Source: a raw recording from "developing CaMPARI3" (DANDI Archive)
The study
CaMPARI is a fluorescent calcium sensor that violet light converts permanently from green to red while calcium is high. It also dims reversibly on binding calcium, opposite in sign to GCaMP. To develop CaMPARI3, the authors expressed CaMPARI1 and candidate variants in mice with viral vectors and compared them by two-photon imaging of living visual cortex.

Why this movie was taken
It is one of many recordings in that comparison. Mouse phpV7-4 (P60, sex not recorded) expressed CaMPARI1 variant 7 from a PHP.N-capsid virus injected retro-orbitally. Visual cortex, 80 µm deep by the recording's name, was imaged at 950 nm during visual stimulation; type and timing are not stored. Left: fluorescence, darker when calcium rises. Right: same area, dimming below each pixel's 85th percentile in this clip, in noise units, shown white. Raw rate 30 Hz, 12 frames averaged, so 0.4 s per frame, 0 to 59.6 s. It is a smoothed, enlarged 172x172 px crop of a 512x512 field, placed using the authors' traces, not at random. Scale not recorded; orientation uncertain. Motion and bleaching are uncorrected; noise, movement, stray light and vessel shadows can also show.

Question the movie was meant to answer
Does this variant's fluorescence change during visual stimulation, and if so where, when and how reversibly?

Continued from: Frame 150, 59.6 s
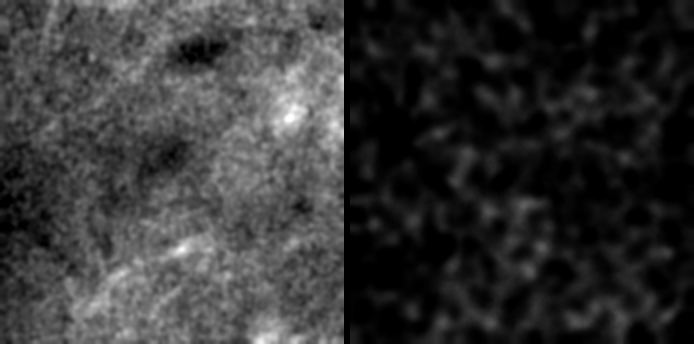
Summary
In superficial visual cortex, synaptic input or firing lets calcium into axons, dendrites and other neuronal parts. CaMPARI1 variant 7 dims as it binds calcium, then brightens as pumps and exchangers clear it. Here the neuropil carried most of the sensor, with no clear cell bodies.

The clip opened with the tissue already dimmed; it brightened by 4% until 6.8 s. After a faint dip at 8.4–11.6 s, shared dips bottomed at 18.4, 20.8, 24.8 and 29 s. The deepest began near 35.5 s, reached almost 7% of recorded brightness at 40.0 s and had partly recovered by 42.4 s. Further troughs came at 47.6, 54.8 and 58.4 s. A site on the curved process's lower segment dimmed sharply at 20.8–21.2 s. A structure in the bright patch did so at 39.6–40 s and 48.4–48.8 s.

Shared, reversible calcium entry could explain these cycles, and so could blood volume. Sideways movement was minimal and fine structures did not blur consistently, but depth shifts too small to see remain possible.

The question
The movie answers only partly. Fluorescence did change, nearly everywhere at once and most strongly at 40.0 s, with larger local falls in the bright patch and on the lower segment. Dips reversed within seconds, but the bright intervals sank from 6.8 s to 33 s (about 2%) to 52.4 s (about 3%), so bleaching or drift may underlie a slow decline.

Whether vision caused the dips is not answered. Stimulus times are missing. A related CaMPARI study used 4 s gratings with 4 or 8 s of grey (PMC9871923); area-wide fluorescence here did not clearly repeat at 8 or 12 s. Nor does this chosen crop show that the variant failed.

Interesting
1. The lower-segment site lost about 11% near 21 s while its surroundings lost 2–3%, and recovered within about 2 s with its neighbours little changed. It is the best candidate for a local calcium signal, perhaps a dendrite or bouton cluster. Confidence is moderate that it is local, low that it is calcium. Test: image a small volume with a calcium-insensitive red marker and repeat identical stimuli.

2. Area-wide dips recurred irregularly, and also appeared in another recording from this mouse. They might follow neuropil activity, arousal or blood volume. In V1 expressing plain GFP, gratings lower fluorescence through vessel changes (PMC12119086), the same sign as this sensor's response. I am confident of the dips, not of their cause. Test: record pupil, running and labelled plasma, with a GFP control.

3. The bright patch fell about three times as far as the tissue average near 40 s and about four times near 48 s, peaking later than the tissue only in the second, yet not disproportionately near 54 s. It may be a structure recruited by only some episodes, or one that slips out of plane. Confidence is low, because its shape changed. Test: the same volume imaging, and whether blocking glutamate receptors abolishes the events.

